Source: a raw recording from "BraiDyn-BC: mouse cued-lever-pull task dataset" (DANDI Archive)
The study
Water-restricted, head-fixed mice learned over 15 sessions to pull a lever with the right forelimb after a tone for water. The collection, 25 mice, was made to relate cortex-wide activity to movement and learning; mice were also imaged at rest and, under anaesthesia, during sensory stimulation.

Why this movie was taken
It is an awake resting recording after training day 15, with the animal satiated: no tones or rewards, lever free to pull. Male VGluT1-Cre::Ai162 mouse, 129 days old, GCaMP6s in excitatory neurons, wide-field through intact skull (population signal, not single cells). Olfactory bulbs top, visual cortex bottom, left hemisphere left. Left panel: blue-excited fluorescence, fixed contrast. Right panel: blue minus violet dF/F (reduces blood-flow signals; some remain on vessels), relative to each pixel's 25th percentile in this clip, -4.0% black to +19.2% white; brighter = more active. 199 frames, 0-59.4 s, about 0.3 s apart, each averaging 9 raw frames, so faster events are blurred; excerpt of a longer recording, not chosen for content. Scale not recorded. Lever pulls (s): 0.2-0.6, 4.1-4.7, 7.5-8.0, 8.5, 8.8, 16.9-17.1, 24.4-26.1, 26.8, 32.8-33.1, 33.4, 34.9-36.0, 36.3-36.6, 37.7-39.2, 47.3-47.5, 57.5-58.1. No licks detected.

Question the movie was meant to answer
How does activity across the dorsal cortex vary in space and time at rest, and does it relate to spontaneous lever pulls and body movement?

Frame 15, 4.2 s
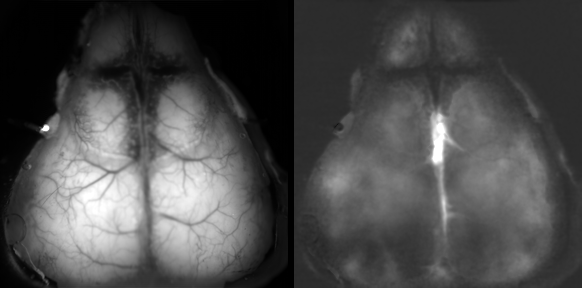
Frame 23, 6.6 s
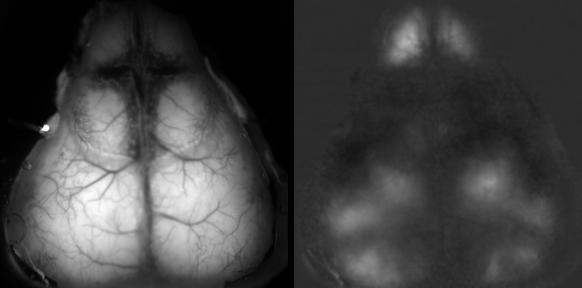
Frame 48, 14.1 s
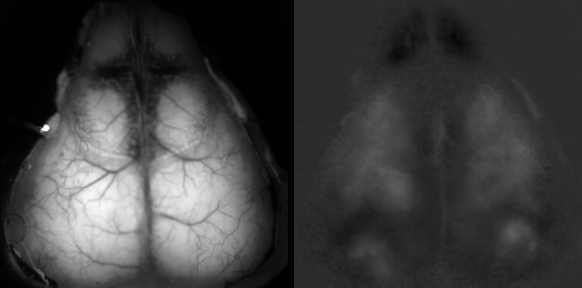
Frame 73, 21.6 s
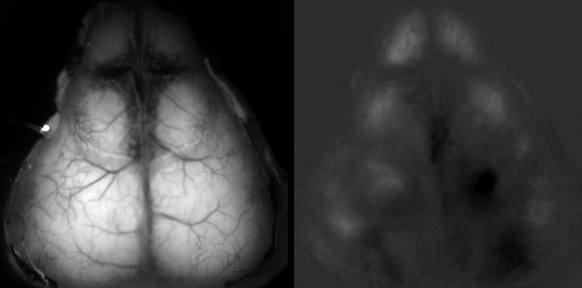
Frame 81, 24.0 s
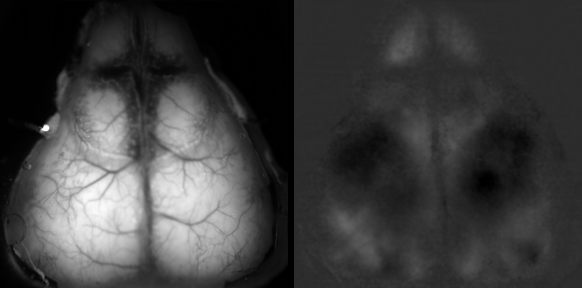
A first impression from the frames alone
One compact limb-cortex node per hemisphere appears to swing both high and low, sometimes on one side only. The small round right-sided low at 21.6-24.0 s seems to lie where the right focus is brightest at 6.6 s. The small left-sided low core at 28.2-28.8 and 46.5 s seems to lie at the mirror position, where the left focus is brightest at 49.2-52.5 s. The notes treat the right low as a single oddity; the left counterparts suggest a fixed module, perhaps hindlimb or trunk representation, whose two sides can uncouple and take turns being low. It could reflect weight shifting between limbs, local inhibition, or a local blood supply that modulates both sides separately. Positions were matched by eye, and the right low at 21.6 s came mostly from the violet reference.

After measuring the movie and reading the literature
Mirror-image cortex spots that sometimes darken on one side
In one minute from one resting mouse, a small spot on each side of the cortex, probably the hindlimb area, brightened and darkened at a fixed place, usually with its twin but three times darkening on one side only.

Not shown first: I could not test whether these spots are hindlimb cortex or whether limb posture drives them, and the movement tests available came out against or short. Load-cell movement does not track left-right difference, and asymmetry changes at lever-pull onsets are not significant (P = 0.058).

What is seen is a compact medial patch in each hemisphere that is both hot spot and cold spot. The dark right spot at 20-24 s and bright right spot at 5-7 s share a centre within about 5 pixels; left lows and highs agree within about 7, in patches 20-28 pixels wide. The reader's match by eye is confirmed. The doubt about the violet reference is mostly answered: blue itself falls 1.8% against its surround on the right, with violet up 0.3%. The left low is weaker: its tail leans on violet, and regression correction leaves only -0.26 there, although that correction also removes calcium signal. Motion is negligible.

A spatial decomposition gives each side its own medial component, with a more lateral, forward pair. This repeats in 4 of 5 other movies, two of the same mouse and two of other mice. Hindlimb medially and forelimb laterally is the likely labelling, by position alone.

The one-sided lows do not repeat. By a fixed rule there are 3 runs in the main movie (two in one right episode, one left) and 0 in 5 other movies. Within the main movie 9 of 48 mirror sites show such runs; the node has the longest total, 3.9 s, but it was picked after viewing. The two nodes mostly move together: whole-signal r = 0.93, local r = 0.51 corrected and 0.37 blue. So uncoupling is real here but partial, neither unique to this node nor an alternation.

In this movie local blue leads and opposes violet by about 0.6 s, as expected if activity precedes blood volume. The relation is weaker in other movies, and violet was derived from the other two signals.

Averaging nine frames cannot create episodes lasting seconds, and blue alone shows the lows, but 'low' is relative to this clip's own baseline and the clip is a tenth of the recording.

The nearest known result, PMC6510533, found awake ongoing activity largely bilateral with area-dependent departures; LocaNMF (PMC7179949) separates limb regions by side. The source paper's searched passages do not report these events. What remains new is a few seconds in one mouse: an ordinary limb area with a small side-specific signal on a shared brain state.

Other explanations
1. Blood-flow or correction artefact as whole cause: about 10%. For: violet contributes, especially the left low's tail; regression correction shrinks the lows to -0.87 right and -0.26 left, though its slopes are negative (-0.79, -0.65) so it also removes calcium signal. Against: blue falls while violet rises.

2. Active local or interhemispheric inhibition of one node: about 12%, untested. For: the right spot lags its surroundings at 22.5 s (B 2.1 vs 3.8). Against: local left-right r is positive. Missing one-sided input fits equally.

3. Trunk or posterior parietal area, a relabelling compatible with the explanation: about 20%.

4. General local asymmetry with nothing special about this node: about 30%, overlaps the explanation. For: 9 of 48 sites show one-sided lows and lateral visual cortex has lower homotopic r. Against: the node has the longest total.

5. Alternation ('taking turns'): not supported; 3 runs, two of them one right-sided episode.

6. Motion or baseline: under 3%.

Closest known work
NEAREST: PMC6510533 (Shimaoka 2019; passages opened). Same: awake ongoing wide-field activity is largely bilateral, strongly in S1, with area-dependent departures (monocular V1, M2 in task). Differs: no compact limb node or one-sided low in the passages read. Left as new: only that one mouse in one minute showed a few seconds of one-sided low at such a node.

PMC7179949 (LocaNMF; passages opened). Same: separate single-region limb components, S1 informative about paws. Differs: task data, no one-sided suppression in the passages read.

PMC8514445 (MesoNet; passages opened). Same: resting motifs delineate areas. Differs: not asymmetry.

PMC6814845 (passages opened). Same: hindlimb responses contralateral first, ipsilateral second. Differs: anaesthetised, evoked.

PMC10097678 (passages opened). Same: S1 encodes limb position. Differs: forelimb.

PMC8393214 (abstract opening only). Human foot-area deactivation; bears on the inhibition rival.

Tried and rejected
Violet-only right low: rejected. Motion: rejected. Node uniquely decoupled: rejected. Load-cell link: none. Pull-onset link: not significant, P = 0.058, so my earlier reading that asymmetries start or stop at pulls is withdrawn. Alternation: not supported. Replication of one-sided lows: 0 of 5.

Could processing cause it? Nine-frame averaging (0.3 s) cannot make episodes of seconds, though it hides fast events. Population imaging through skull blurs depth and neighbours. Subtraction with unit weight can exaggerate lows, but blue alone shows them. The 25th-percentile baseline is from this clip, so 'low' is relative. The 60 s excerpt limits counts.

Failures: a check errored; a check picture blank, rerun; a check box search sometimes caught the lateral patch; no matching pair in rec_16130811, so a check used assumed positions there; rec_16130673 blue and D disagree (local r -0.06 vs 0.82). A check search was refused, limit reached.

